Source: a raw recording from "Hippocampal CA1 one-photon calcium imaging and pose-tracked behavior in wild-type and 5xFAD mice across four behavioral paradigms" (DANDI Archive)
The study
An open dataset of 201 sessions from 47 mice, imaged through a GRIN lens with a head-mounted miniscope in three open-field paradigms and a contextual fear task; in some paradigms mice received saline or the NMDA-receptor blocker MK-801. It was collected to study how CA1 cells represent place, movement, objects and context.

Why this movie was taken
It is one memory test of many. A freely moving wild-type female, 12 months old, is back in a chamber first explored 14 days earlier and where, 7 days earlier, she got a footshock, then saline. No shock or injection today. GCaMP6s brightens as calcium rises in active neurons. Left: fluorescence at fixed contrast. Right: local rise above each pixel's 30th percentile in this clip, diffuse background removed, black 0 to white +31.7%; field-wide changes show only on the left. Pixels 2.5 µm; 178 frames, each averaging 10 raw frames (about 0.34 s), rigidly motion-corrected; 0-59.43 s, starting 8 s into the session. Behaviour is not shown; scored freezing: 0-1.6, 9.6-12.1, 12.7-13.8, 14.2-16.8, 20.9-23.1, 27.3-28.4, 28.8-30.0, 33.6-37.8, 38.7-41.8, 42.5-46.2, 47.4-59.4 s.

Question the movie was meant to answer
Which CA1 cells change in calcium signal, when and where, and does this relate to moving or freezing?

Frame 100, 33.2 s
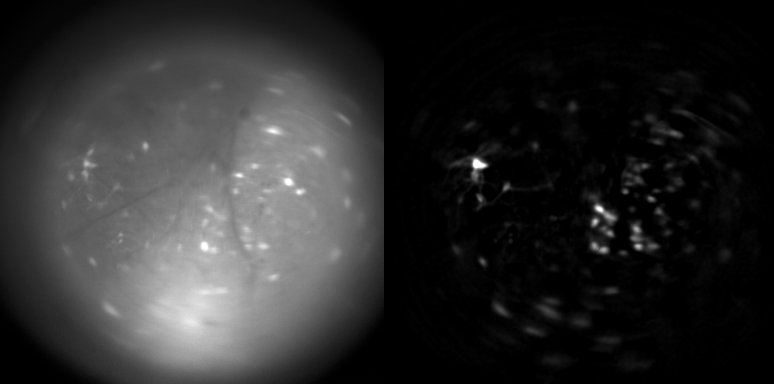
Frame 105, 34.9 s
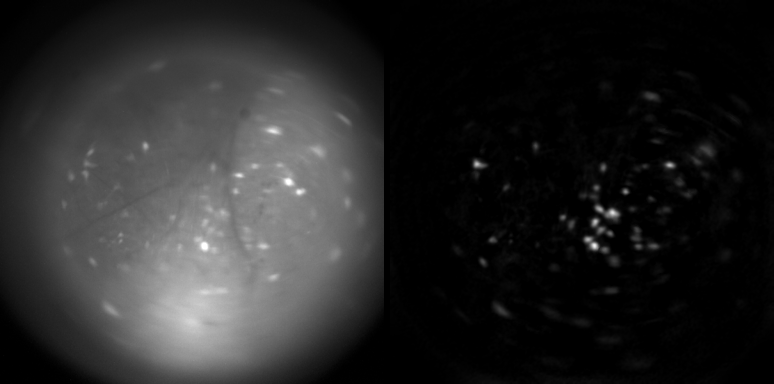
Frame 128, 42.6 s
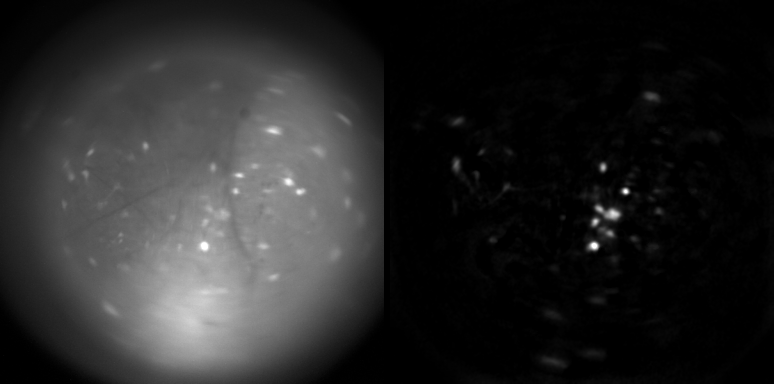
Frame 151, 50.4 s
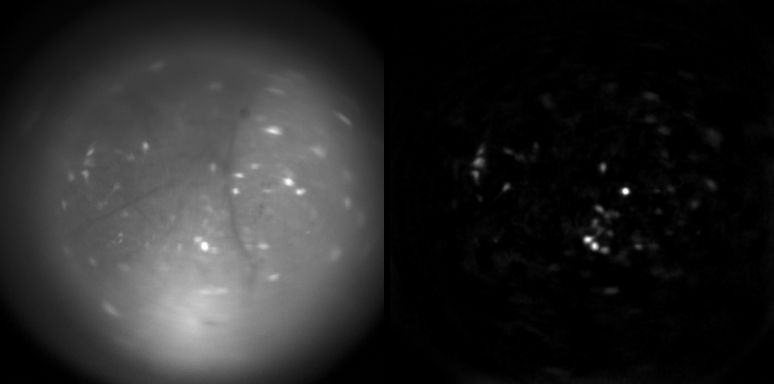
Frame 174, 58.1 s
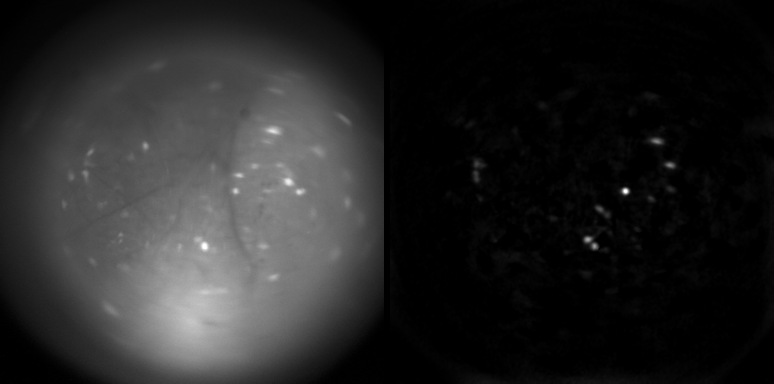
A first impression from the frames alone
After about 33 s CA1 shifts from turnover of different cells to repeated reactivation of one assembly every few seconds. Frames and notes: before 30 s, different sets light in succession. From 33 s, largely the same cluster and row return near 33-34, 38, 42.6, 46-47, 52 and 58.8-59 s, each with a field rise (a weak blip at 41 s is also noted). Gaps of about 4-7 s suggest a slow, irregular rhythm through mostly immobile time. Inference: slow arousal fluctuation, or repeated internally generated recruitment of one context-linked assembly while the animal stays put. A stationary place-field population is the plain alternative, since an animal that stays put would keep using the same cells.

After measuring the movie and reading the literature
A still mouse keeps using the same cells
In one of one clip of this mouse's fear test, once it had largely stopped moving, six of six bursts of hippocampal activity drew on overlapping cells and mostly came with small body movements, which fits cells for one spot being re-used but does not prove it.

The decisive test, cell-set similarity against tracked position, could not be run because position is not supplied. What follows is one clip of one mouse.

The mouse moves around for half a minute and then mostly freezes. The first reader saw CA1 pass from one group of cells after another to one group returning every few seconds. The return is there. Among 139 cell-sized regions, those recruited at six field peaks before 30 s have almost nothing in common (0.02), while six peaks from 33.9 s share cells (0.45); 28 of 139 cells join at least four of the six. Removing glow or the bright cluster keeps the contrast, as does choosing cells from the first half alone. Choosing and scaling them from the second half shrinks it to 0.15 against 0.24. About half of the late similarity comes from some cells simply being more active.

The change is not clean at 33 s: the late set is partly used at 21 s, lost at 25 s, and comes in gradually. One late peak, at 55.4 s, lacks it. Five intervals cannot show a rhythm. The rises instead track movement: from 34 s, four of four interior maxima of the motion index are glow maxima (p=0.02), though two finer glow peaks, at 41.0 and 55.4 s, fall in motion minima.

My explanation, at about 60%, is that a settled animal stops changing its place-cell set, and that each small stir or arousal raises the set for that spot. Events separated by more movement are less alike (partial -0.64, p=0.001), but much of that is the early/late contrast itself, and it is weaker within each half. Published work finds CA1 encoding current location in immobility, mainly in brief active states marked by facial motion (PMC13400744).

Against it, glow begins rising 0.3-1.7 s before eight of eight freezing ends, so an internal change may lead. Cells tuned to the end of freezing remain possible: from 28.4 s, five of five freezing ends recruit the late set, but none of five earlier ones does. Nothing links the cells to shock or context.

Elsewhere support is thin. Low-motion stretches exceed chance in two of four fear-test mice, weakly; high-motion stretches do so too in two. This mouse, nearly stationary in an open field, shows no excess in a lossy video. None of five clips shows a comparable switch. Ten-frame averaging may merge staggered cells and the clip is a fraction of the session, but neither would choose the same cells repeatedly. The record does not report it, and no source paper was found.

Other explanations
1. Memory-linked or internally generated return of one assembly, about 12%. For: late similarity exceeds the rotation null; troughs precede freezing ends; two fine glow peaks occur in motion minima. Against: 4 of 4 interior motion maxima match glow; nothing ties the cells to shock or context.
2. Cells tuned to the end of freezing or to arousal, without place, about 15%. For: from 28.4 s, 5 of 5 freezing ends recruit the late pattern (0.36, 0.46, 0.54, 0.62, 0.64). Against: 0 of 5 earlier freezing ends do (0.03, -0.18, -0.20, 0.08, 0.01). A state change over the session would rescue it.
3. Optics or analysis (shared light, cell choice, scaling), about 10%. For: every event has a field rise; late-only ROI choice with scaling shrinks the contrast. Against: glow regression, far ROIs, early-only ROIs, shift at most 0.1 px.
4. Intrinsic 4-7 s oscillator, about 3%: too few events; GCaMP6s decay also spaces peaks.

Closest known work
Nearest: PMC13400744 (opened, passages): head-fixed male mice, probe and juxtacellular recording. CA1 place cells go on encoding location in immobility; whisker-pad motion marks brief active states in which location could be decoded, but not in quiet immobility. Same: small movements in a still animal raise a CA1 set. Differs: spikes, no fear, position known. Left as new: only one example, by calcium imaging, in a freely moving fear-tested female, with place untested.
PMC12517686 (opened, passages): CA1 synchronous ensembles in immobility and locomotion, about 25 ms, novel maze; much faster, no motion-linked return of one set.
PMC7359370 (opened, passages): ventral CA1 correlated ensembles at contextual fear retrieval, strongest outside freezing; ventral, tied to shock cells, across days.
PMC6608968 (opened, passages): CA1 'trace cells' repeatedly activated and correlated with freezing; tone-driven.
PMC8775446, PMC12405281 (not opened): related setting only.

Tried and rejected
Brain motion: shift at most 0.1 px. Shared glow: regressed out, result kept. Cluster alone: far ROIs also recur. Unequal cell activity: about half of late similarity, not all. ROI choice: survives early-only and whole-clip choice, weakened by late-only choice with scaling. Sharp change at 33 s and rhythm: not supported. Elapsed time instead of motion: rejected over all 12 events, but motion is partly confounded with epoch. Same-mouse open field as a replicate: looked positive (0.24), failed the rotation null. Own errors corrected: I had listed 30.0 s among freezing breaks that did not bring the late set, and it does (0.46); I had written five interior motion maxima from 34 s, and there are four.
Data handling: averaging 10 raw frames (0.34 s) hides order within an event and can make staggered cells look simultaneous, but cannot by itself choose the same cells. One-photon light mixes neighbours. The clip is 59 s of a session of about 5 min, so the apparent switch may be one of many.

